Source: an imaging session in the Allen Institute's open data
# When a mouse falls still, inhibition in visual cortex changes hands

Thirty-nine minutes into an hour-long visual task, this mouse licked for the last time. The pictures kept flashing. For the rest of the hour the animal alternated between fidgeting on its wheel and sitting motionless for minutes at a time, with no reward and the same eight images in front of it.

The inhibitory neurons of its primary visual cortex hardly registered that it had given up the task. They reorganised when it stopped moving. About 40% of them went quiet, while another quarter, concentrated near the cortical surface, became much more active. Each picture set the local network ringing at four beats per second, and the well-known response to a missing picture shrank by more than half. When the mouse stirred, all of this reversed, although it never went back to work.

## The circuit and the experiment

Cortical inhibition comes from several families of GABA-releasing interneurons. From other work, parvalbumin (PV) cells inhibit the cell bodies of excitatory neurons, somatostatin (SST) cells inhibit their dendrites, and VIP cells mainly inhibit other interneurons. Layer 1, at the surface, has its own residents, including neurogliaform cells, which release slow, diffuse inhibition onto the tips of dendrites.

In this four-month-old male mouse, interneurons of all families carried the calcium indicator jGCaMP8s. Two-photon imaging followed 588 of them, about 9.5 times a second, at eight depths from 45 to 310 µm in a column 400 µm wide. Activity is given as ΔF/F, the fractional rise in a cell's fluorescence above its baseline. The cells' molecular identities are unknown, so every assignment to a family below is an inference.

The mouse saw natural images from its training set, each for 250 ms with 500 ms of grey between them. An image repeated several times and then changed, and licking after a change earned water. Occasionally a flash was omitted. Five minutes of grey screen came before and after the task, and a short film, repeated ten times, ended the session.

Performance was weak. During the "licking period" the mouse caught 40 of 144 changes (28%), and it also licked at 12% of comparable repeats. It then ignored 126 changes in a row. That final stretch contained 9.5 minutes of stillness, mostly in two long spells, and 10.6 minutes of restlessness. "Still" means that the wheel moved during less than 2% of the surrounding half minute. "Restless" means small shuffles, averaging only 0.4 cm/s. No pupil measurement was available, so stillness suggests low arousal but cannot be equated with drowsiness or sleep.

## Two sets of interneurons trade places

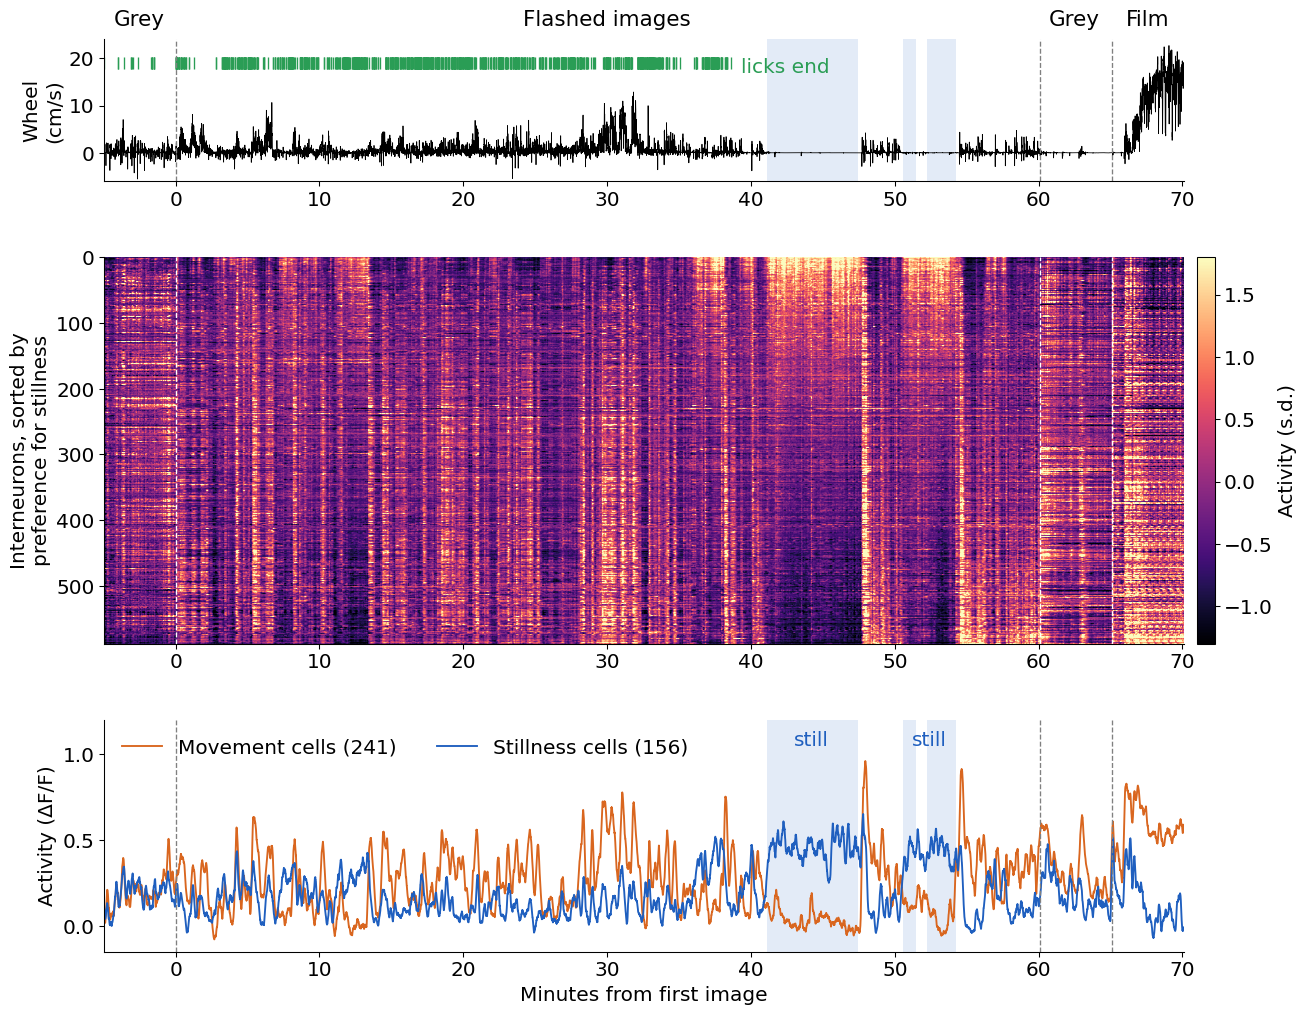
The figure shows the wheel and licks, every cell's activity, and the averages of two opposed groups. In 241 cells (41%), activity was consistently lower in stillness than in restlessness, falling on average from 0.35 to 0.05 ΔF/F. I call these movement cells. Another 156 (27%), the stillness cells, rose from 0.15 to 0.45. The groups are the two ends of a continuum. Because they partly cancel, the average over all interneurons moved only from 0.24 to 0.18, concealing most of the change. The typical cell changed three times as much on falling still as it did between the licking period and restlessness.

Each cell kept its preference. The size and direction of its change in the first spell predicted those in the second with a correlation of 0.95. Of 180 cells that rose clearly in the first spell, 99% rose again.

The focus drifted by 6 to 15 µm over the session, but steady drift cannot produce a change that comes and goes twice. Nor is the effect a general brightening or dimming of the tissue. Opposite cells lay side by side, and their raw fluorescence changed three to four times as much as the surrounding mesh of fibres, the neuropil. The rapid calcium events that indicate firing followed suit, increasing 2.7-fold in the typical stillness cell and falling to about a quarter in the typical movement cell.

Complete immobility was not required. The same pattern appeared at about half strength in quieter stretches of the task, around minutes 12 and 37, while the mouse was still licking. Nor was immobility enough. When the mouse sat motionless facing the grey screen after the task, the stillness cells averaged just 0.18. The animal may have been more alert then, since the movement cells were also fairly active. But even within the still spells, a single omitted flash lowered the stillness cells by 0.06. Their high activity probably requires both a quiet brain state and visual input.

Opposed state preferences among interneurons are known. Bugeon and colleagues (2022, Nature) found that they follow molecular subtype and correlate with which acetylcholine receptors a subtype expresses, excitatory or inhibitory. A fall in acetylcholine during stillness could therefore withdraw drive from one group and release the other. That is a plausible mechanism here, although it was not measured.

## Stillness cells lie above, image-driven cells below

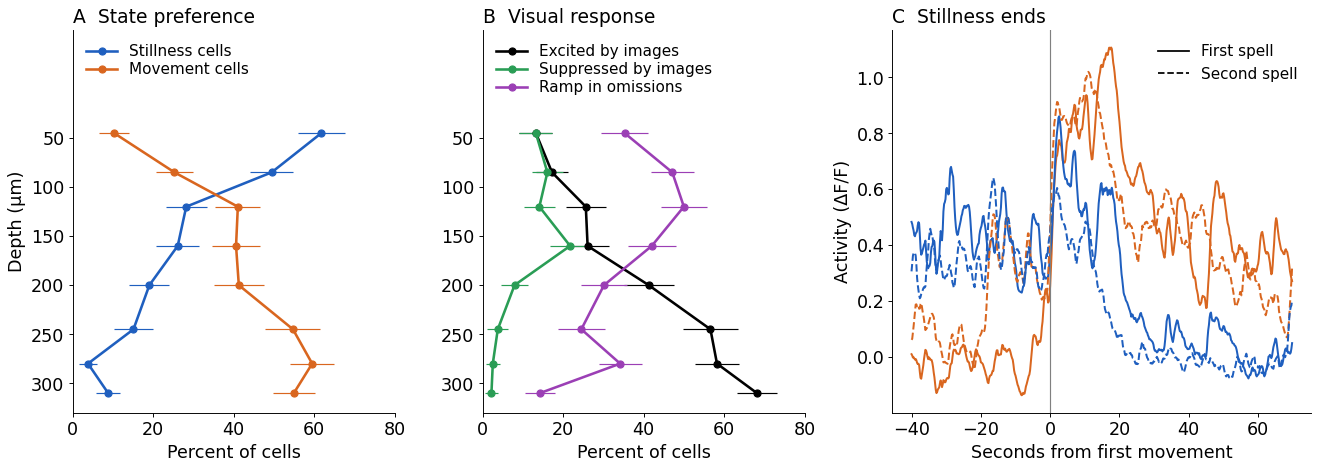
State preference changed steeply with depth (panel A). At 45 and 85 µm, roughly layer 1 and its lower border, 55% of interneurons were stillness cells and 19% were movement cells. At 245 to 310 µm, the proportions were 9% and 57%. Stillness cells made up 62% of the shallowest plane and only 4% of the plane at 280 µm.

Visual drive ran the other way (panel B). Repeated images excited 226 cells overall, but only 15% of the superficial cells against 62% of the deep ones. Sixty cells were suppressed by images, and these were mostly shallow: 15% of cells down to 200 µm and 3% below. Subtracting the neuropil signal in full lowered the excited shares to about 10% and 35%, but left the gradient. It probably reflects the changing mix of families with depth and the deeper cells' closeness to the visual input ascending from layer 4.

The preference of the surface for stillness is a surprise. In the Bugeon study, the families that dominate the uppermost cortex were on average more active during running, while PV basket cells favoured quiet, synchronised states. Here the deep planes, where basket cells should be common, mostly lost activity. That study used running as its active state, whereas the comparison here is with fidgeting under flashing images, so the results need not conflict.

The same study also found two superficial exceptions that preferred quiet states: one neurogliaform subtype and a putative layer 1 VIP type. These are the best candidates for the shallow stillness cells. If many are neurogliaform, stillness might shift inhibition towards the dendritic tips, where feedback from other cortical areas arrives. This is only a guess, and in that study the subtypes preferring quiet sent less of their axon into layer 1, not more.

## Stirring recruits one group at once and quiets the other slowly

The two largest surges of interneuron activity in the session came at the ends of the two still spells (panel C). More than 85% of cells increased their activity, and the population average climbed from 0.16 to 0.68 and 0.62 over the following 15 seconds. The wheel was turning at only about 1 cm/s. A third surge, to 0.60, came when the mouse began to move during the film. Once it was running steadily at 14 cm/s, the same population averaged only 0.30. The cells seem to care more about the transition out of rest than about speed. Before the second surge, movement cells began to rise nearly 20 seconds ahead of the first clear wheel movement.

The stillness cells did not switch off when movement began. They joined the surge briefly, and took 21 and 13 seconds to fall halfway to their restless level.

Two events are thin evidence, but the same delay ran through the earlier licking period, which played no part in defining the groups. Movement cells tracked the wheel moment by moment, with a correlation of 0.63. Stillness cells had no relation to current movement (−0.01) and were most opposed to movement 16 seconds earlier (−0.26). Movement in the preceding 10 to 40 seconds predicted lower activity in 98% of them, and the average effect exceeded all 300 comparisons with time-shifted behaviour. Most other interneurons and the neuropil showed a weaker version of this late dip. Changes in blood flow could contribute, although the rapid calcium events fell too. During sustained running, the superficial stillness cells dropped to their baseline.

Direct synaptic inhibition from the movement cells would act within a fraction of a second, so it cannot by itself explain this delay. A fast excitation followed by a slowly building neuromodulatory suppression would fit better. Whatever the cause, the stillness cells partly reflect how active the animal has been over the past half minute.

## In stillness, each picture makes the network ring

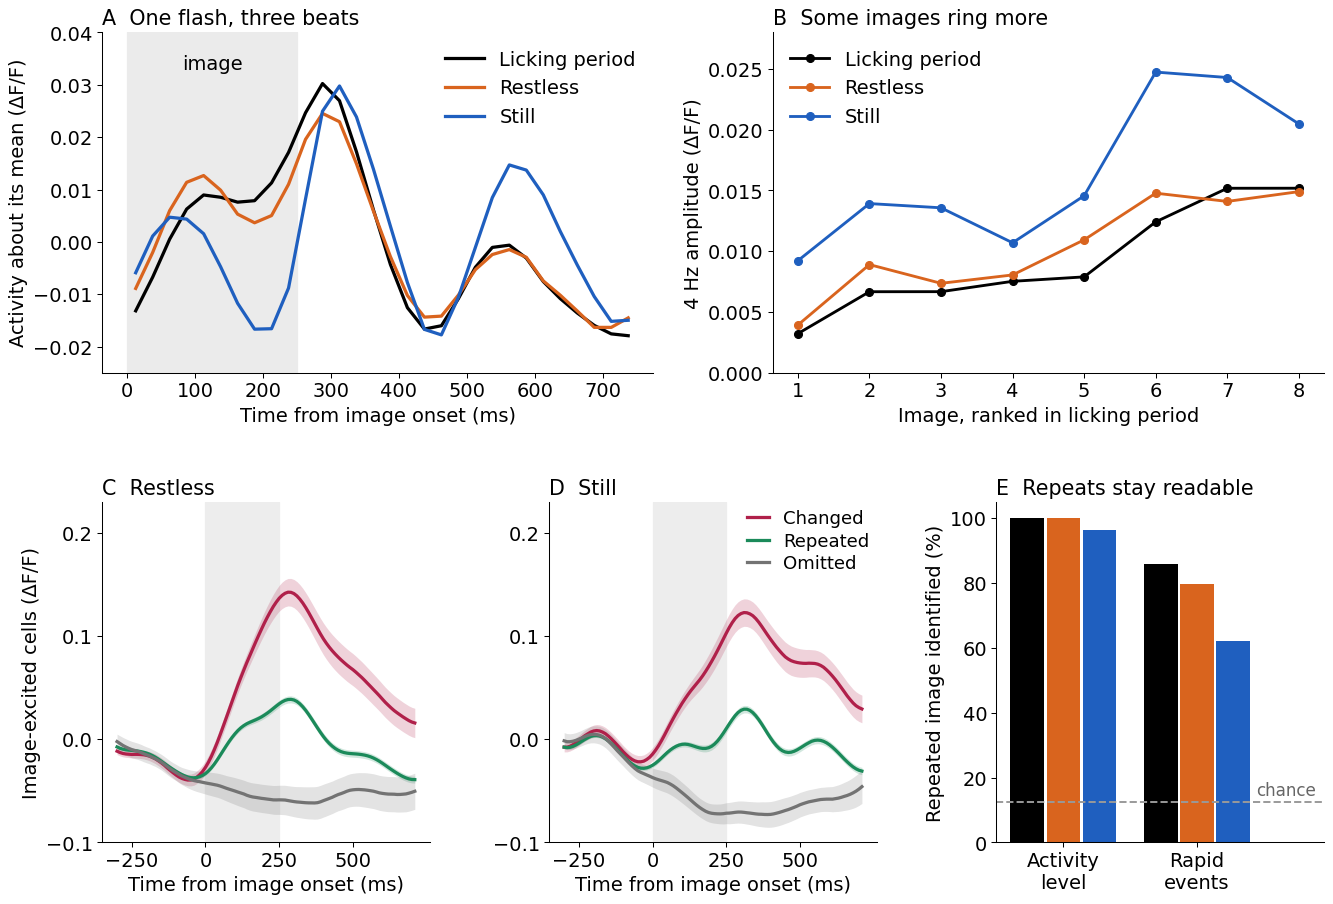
During stillness, one flash produced three beats of population activity, peaking about 60, 310 and 560 ms after image onset (panel A). The first two could be responses to the image appearing and disappearing. The third came 310 ms after the screen had turned grey, with no further change on it.

Weaker beats were present in every state, but stillness made them dominant. The 4 Hz component of the response grew from 0.010 ΔF/F in restlessness to 0.018, reaching the same size in both spells. Meanwhile the simple once-per-flash rise and fall shrank from 0.014 to 0.005. All eight depths beat together, within about 20 ms. In the licking period, too, ringing was strongest when the mouse moved least (correlation −0.56) and when the stillness cells were most active (0.39).

Some pictures rang much more than others (panel B). The eight images spanned about a fivefold range during the licking period, and their strengths were closely correlated with those in stillness (0.92). The rhythm also needed renewing. When a flash was omitted, its amplitude fell from 0.021 to 0.003, and it returned with the next image. No such rhythm appeared when the mouse sat still facing the grey screen.

This resembles the roughly 5 Hz oscillation that familiar stimuli evoke in mouse visual cortex, which outlasts the stimulus and has been attributed to strengthened recurrent connections (Gao and colleagues, 2021, Journal of Neuroscience). Loops through the thalamus are another proposed source. The present session suggests a heavily damped resonance, set off by the picture and amplified by quiet.

Two cautions apply. The stimulus is built from 250 ms steps, which itself favours exactly 4 Hz, and only one clear beat followed the response to the image's disappearance. And the rhythm was strong in the neuropil. Three quarters of cells showed it, but only about a sixth of the raw amplitude remained when the neuropil was subtracted in full. It is safely a property of the local inhibitory network, and less certainly of each cell's firing.

## The pictures still get through

In the licking period, image-excited cells rose 2.6 times as much for a changed image as for a repeated one, a standard result usually attributed to adaptation. The preference was widespread: 77% of all interneurons responded more to a change, or 52% with the strictest neuropil correction, and almost none responded less.

Stillness altered the timing of these responses more than their size (panels C and D). The early rise weakened, and more activity came late, in the third beat, so that each flash stood out less from the grey just before it. But compared with an omitted flash, a repeated image added 0.082 ΔF/F in restlessness and 0.075 in stillness. A changed image added 0.16 and 0.15. The strictest neuropil correction put the losses at about a quarter and a seventh. The extra response to a change was about 0.08 in both states, so the circuit's preference for what is new was neither lost nor clearly sharpened.

The cells also went on signalling which picture was present (panel E, coloured as in A). A readout of their activity levels, trained on the licking period, identified the repeated image on over 99% of new flashes during licking and restlessness, and on 96% in stillness. Chance is 12.5%. Those levels build up over several flashes. From the rapid calcium events of a single flash, the readout scored 80% in restlessness and 62% in stillness, but 74% in both when retrained within each state. The pattern of activity therefore shifted while remaining informative. Visual input was clearly reaching the cortex, although partial eyelid closure cannot be excluded.

Nor were the mouse's failures for lack of a change signal in these cells. While it was still earning rewards, responses were, if anything, smaller on caught changes than on missed ones (0.14 against 0.17), a marginal difference once image and movement are allowed for. The decision to respond was presumably limited elsewhere.

## The response to a missing picture survives giving up, but fades in stillness

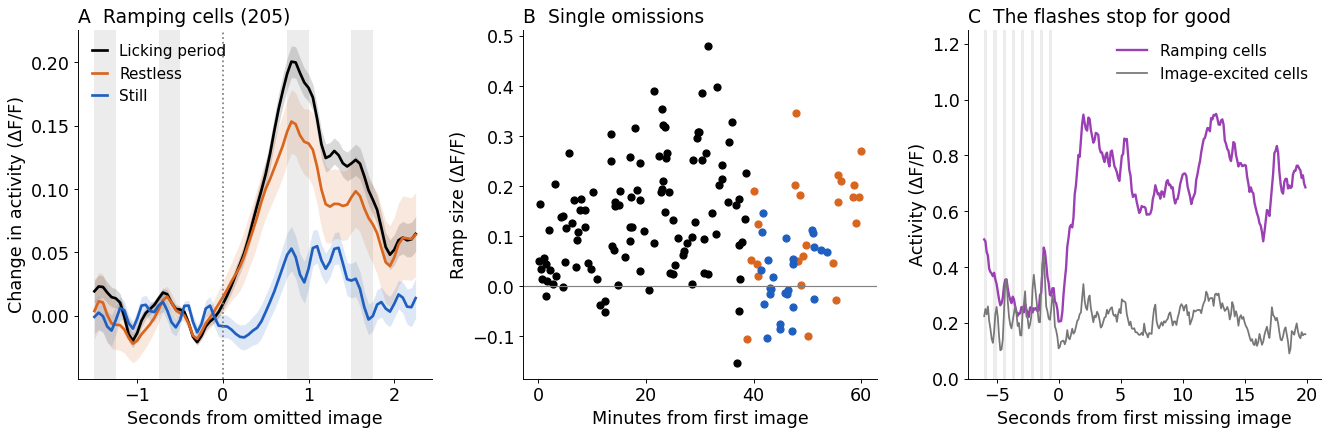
When a flash was omitted during the licking period, 205 cells (35%) climbed steadily until the next image cut them off (panel A; grey bars mark images). They made up about 40% of cells down to 200 µm and 24% below. Few were excited by repeated images, and 115 were movement cells. VIP cells are known to ramp in this way with familiar images (Garrett and colleagues, 2020, eLife), and probably form part of this group.

The ramp survived the mouse's giving up. Late in the gap it measured 0.14 ΔF/F during the licking period and 0.11 during restlessness. In stillness it measured 0.02, significantly less than in restlessness (26 and 24 omissions, p = 0.002). It was not produced by movement at the moment of omission: outside the still spells, 25 omissions with no licking or wheel movement gave a full ramp of 0.17.

The loss was not absolute (panel B). The ramp averaged zero in the first, longer spell, but 0.07 over six omissions in the second. Measured from the dip at the start of the gap, about 40% of the restless rise remained in stillness.

Such ramps are often read as a signal that an expected event has failed to occur. The end of the task offered one natural test (panel C). When the flashes stopped for good, the ramping cells kept climbing for two seconds, well past the time at which the next two images were due, and reached 0.95. They averaged 0.76 over the next half minute, against 0.29 before, while the wheel barely moved. Within two minutes they had sunk back to near their earlier level.

That is a single event, and the end of the stimuli may itself have been arousing. It nevertheless agrees with electrical recordings in which visual cortical firing ramps through an omission without marking its time (Nitzan and Buzsáki, 2025, Science Advances). A simple account is that arousal supplies these cells with steady excitation and each picture knocks them down through inhibition. Omitting a picture lets the excitation show. In stillness there would be little excitation to reveal.

## Few interneurons are indifferent

Judged only by their average response to repeated flashes, 302 cells, about half, would be called unresponsive. Most of them responded to something else: a particular image, a change, a gap or the film. The film alone drove repeatable activity in 75% of all cells, including 52% of the superficial cells and 89% of the deep ones.

Just five of the 588 showed no detectable response to anything on the screen, and all five varied with state or movement. The number rises to about 40 if only rapid calcium events are counted. Either count is generous, because thousands of flashes expose tiny effects and silent cells are easily missed in the images. It fits the established view that interneurons pool input from many neighbours, so that almost any local event reaches them.

## What this session suggests

In one mouse, with two main spells of stillness, the step from fidgeting to sitting motionless altered cortical inhibition far more than the step from performing a task, poorly, to ignoring it. The restless circuit had active deep interneurons and ramps in the gaps. The still circuit had active superficial interneurons and a shared 4 Hz beat. Both signalled which picture was on the screen and when it changed. Whether the superficial cells help to impose the quiet state or merely follow it is open. Identifying them molecularly, and silencing them during stillness, would be the direct test.

